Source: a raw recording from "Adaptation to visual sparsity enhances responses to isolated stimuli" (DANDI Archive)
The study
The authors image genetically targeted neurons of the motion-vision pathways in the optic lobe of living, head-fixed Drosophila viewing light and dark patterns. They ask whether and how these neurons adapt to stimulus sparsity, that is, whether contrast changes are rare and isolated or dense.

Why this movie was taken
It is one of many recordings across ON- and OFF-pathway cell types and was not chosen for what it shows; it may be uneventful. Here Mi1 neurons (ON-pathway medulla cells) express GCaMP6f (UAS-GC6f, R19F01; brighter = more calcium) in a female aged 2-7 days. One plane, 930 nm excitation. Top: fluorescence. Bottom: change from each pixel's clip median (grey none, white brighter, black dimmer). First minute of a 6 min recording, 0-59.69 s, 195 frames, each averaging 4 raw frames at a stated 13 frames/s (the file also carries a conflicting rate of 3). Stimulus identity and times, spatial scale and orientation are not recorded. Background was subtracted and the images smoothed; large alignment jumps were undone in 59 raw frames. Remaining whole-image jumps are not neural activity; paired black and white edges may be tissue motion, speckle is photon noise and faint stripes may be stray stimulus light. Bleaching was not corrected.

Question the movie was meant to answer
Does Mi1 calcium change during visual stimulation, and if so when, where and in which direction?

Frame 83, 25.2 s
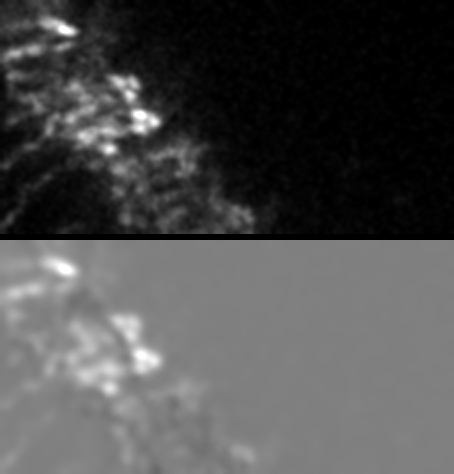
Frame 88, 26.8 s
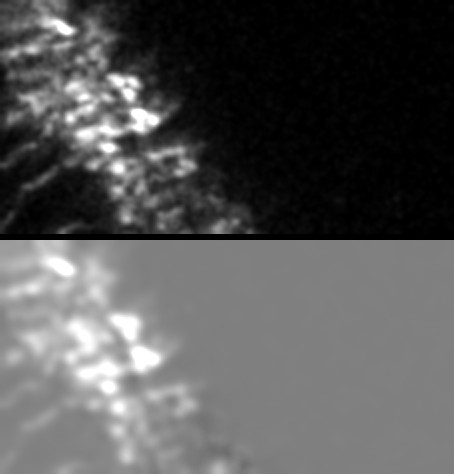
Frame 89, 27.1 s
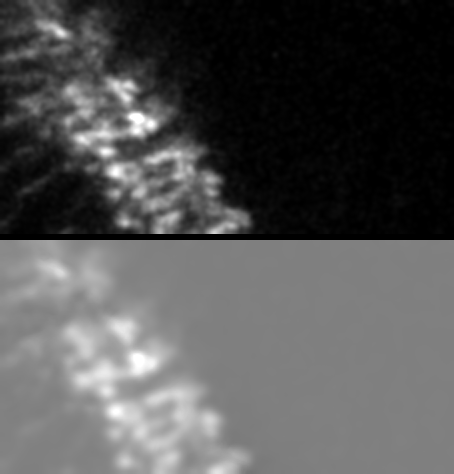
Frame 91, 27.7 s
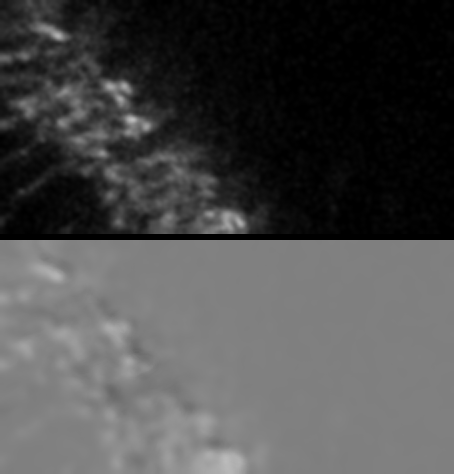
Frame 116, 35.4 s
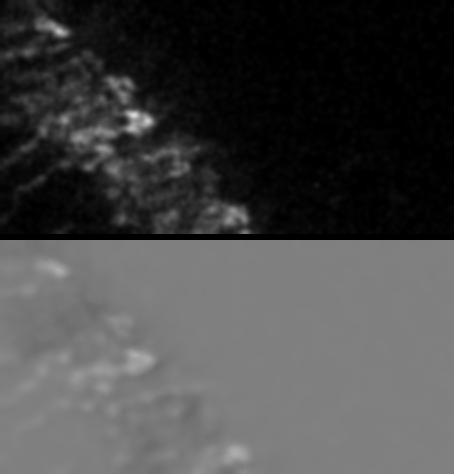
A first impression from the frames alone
Mi1 columns ahead of an oncoming wave dip just before they surge. Both waves leaving the original end follow the same order. The end rises, the block ahead of it loses calcium, and the block then surges. It sags at 25.2-26.2 s before 26.8 s. It falls from 54.8 to 55.4 s, when farther columns reach or go below their median, before the surge at 56.0 s. Known antagonistic surrounds of Mi1 could produce such a dip when light reaches neighbouring columns. A dark phase in the stimulus, or the end of an unrelated earlier response, would look the same. The two reverse waves are weaker tests, because the columns ahead were already low. If real, the dip could sharpen the contrast of each column's response, and it would suggest lateral interaction is visible in raw calcium.

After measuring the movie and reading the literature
Brief calcium dip before some Mi1 waves
In one fly, light-sensitive medulla neurons lost some calcium for less than a second before three of four sweeping activity waves, but in most places calcium did not clearly drop below its earlier level, so the dip may be an earlier small response ending or an effect of the unrecorded stimulus and does not show inhibition between neighbouring columns.

Mi1 cells respond to local brightening, and neighbouring columns see neighbouring points, so moving light should cross the layer as a wave. Four waves cross this field, two each way. The first reader saw columns ahead of the two forward waves lose calcium just before surging, and suggested antagonistic surrounds.

What cannot be tested comes first: the stimulus is unrecorded, no repeated sweeps or inhibitory block are available, and no other Mi1 movie has comparable waves. What could be tested goes partly against the claim.

A fall precedes three of four waves in this one fly. It is clear in 10/12, 14/14 and 11/12 position bins for waves one, two and four, but only 3/14 for wave three. Wave three's columns were below their clip median, yet later sank lower still, so a dip was not hidden by a floor. A real undershoot, below the level before the preceding bump, is found in only 8 of 52 bins, six of them in wave two, which runs into a focus break.

In the last wave, the cleanest, 93-97 % of bright pixels fall to 61-68 % in two frames with steady registration, faster than any of 30 wave-free frames. But the preceding bump peaks at the same time everywhere (slope 0.04 frames per 100 px, wave 0.80), and the fall takes the level back to pre-bump, on average -0.01, with the farthest bins slightly lower. In the block the decay resembles the wave's own. The simplest reading is a wide-field response ending.

In waves one and two the fall does travel at about wave speed. That favours a leading phase moving with the stimulus. A surround would do this; so would local darkening. The Tm1 (OFF) movie, apparently shown a similar opening sequence, has four sweeps in the same order whose timing offsets to Mi1 nearly cancel across directions, so the moving object may excite ON and OFF cells almost together. This is inference from another fly.

Processing did not obviously create the fall: it scales with brightness, unlike an additive background error, and off-tissue pixels do not change. Frame averaging could blur but not create it; a one-minute excerpt with four waves leaves selection possible.

The source's full text was unavailable and its abstract is silent. Mi1 inhibition, its biphasic kernel and center-surround organization of medulla neurons are already described or cited (PMC13211874). Verdict: a real but inconsistent fall; lateral inhibition neither shown nor excluded.

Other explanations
(1) Local dark phase of the moving stimulus (included in the 72 %, about half of it for E1/E2). For: travelling falls in E1/E2; in the Tm1 movie, wave centroids differ from Mi1 by -3.1, +3.0, +2.6 and -2.9 frames (Mi1 minus Tm1), nearly cancelling over opposite directions, which suggests the moving object excites ON and OFF cells almost together. Against: different fly, shared stimulus only inferred, E3 has no dip.
(2) Surround/lateral inhibition (the reader's reading), about 17 %. For: E1/E2 falls travel; E4's fall is faster than any in 30 wave-free frames and its far bins trend below pre-bump. Against: E3 has none, E4 is near-synchronous, only 8/52 bins undershoot.
(3) Motion or focus, about 11 % as main cause. For: E2 frames 127-129, E1 drift. Against: E4 steady.
(4) Background subtraction when a bright wave scatters light: tested, unlikely. It would remove equal amounts from all pixels; instead E4 block drops 67 units in the dimmest quarter and 728 in the brightest, and off-tissue level is unchanged (3.1 to 2.9).

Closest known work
PMC13211874 (opened in passages), nearest: Mi1 GCaMP6f has a fast ON and slow OFF temporal subfield, 'as described before (Arenz et al., 2017)'; GABAergic C2 reduces and sharpens Mi1 responses, pools neighbouring columns and 'may also establish' inhibitory center-surround of medulla neurons. Same: Mi1 calcium, inhibition, neighbouring columns. Differs: known stimuli and averages; silencing C2 left the Mi1 spatial field unaltered. Left as new: only a single-trial fall ahead of some travelling waves, cause unknown; not described in the passages read.
PMC8371135 (opened in passages): center-surround calcium fields in Tm9 and opposite-sign surround in CT1; same kind, other cells.
PMC6845231 (opened in passages): glutamatergic and GABAergic inhibition shape Mi1 ON responses; surround invoked for T4/T5, no Mi1 pre-wave dip.
PMC6338461 (opened in passages): connectome, candidate surround neurons for T4/T5.
PMC10673857 (opened in passages): Mi1 responses to discs, no such dip in passages read.
Arenz et al. 2017 not found or opened.

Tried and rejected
One synchronous decline for all events: rejected, E1/E2 falls travel. Pure motion/focus: rejected for E4. Additive background-subtraction artefact: rejected, drops scale with brightness in all five zones tested. 'Reverse-wave columns already low': partly right (14/14 below clip median), but not at floor. E4 half-fall slope of 0.42 in a check goes against synchrony but is biased, since the wave truncates the fall earlier in near columns; bump-peak and 80 % times were used instead. Minimum-frame slopes unstable, not used. First registration script failed, redone.
Excerpting and averaging: four raw frames per movie frame (0.31 s) hide anything faster and blur wave onset, which cannot create a fall lasting 2-3 frames; only four waves exist in this one-minute excerpt, so selection of two agreeing waves is a real risk.

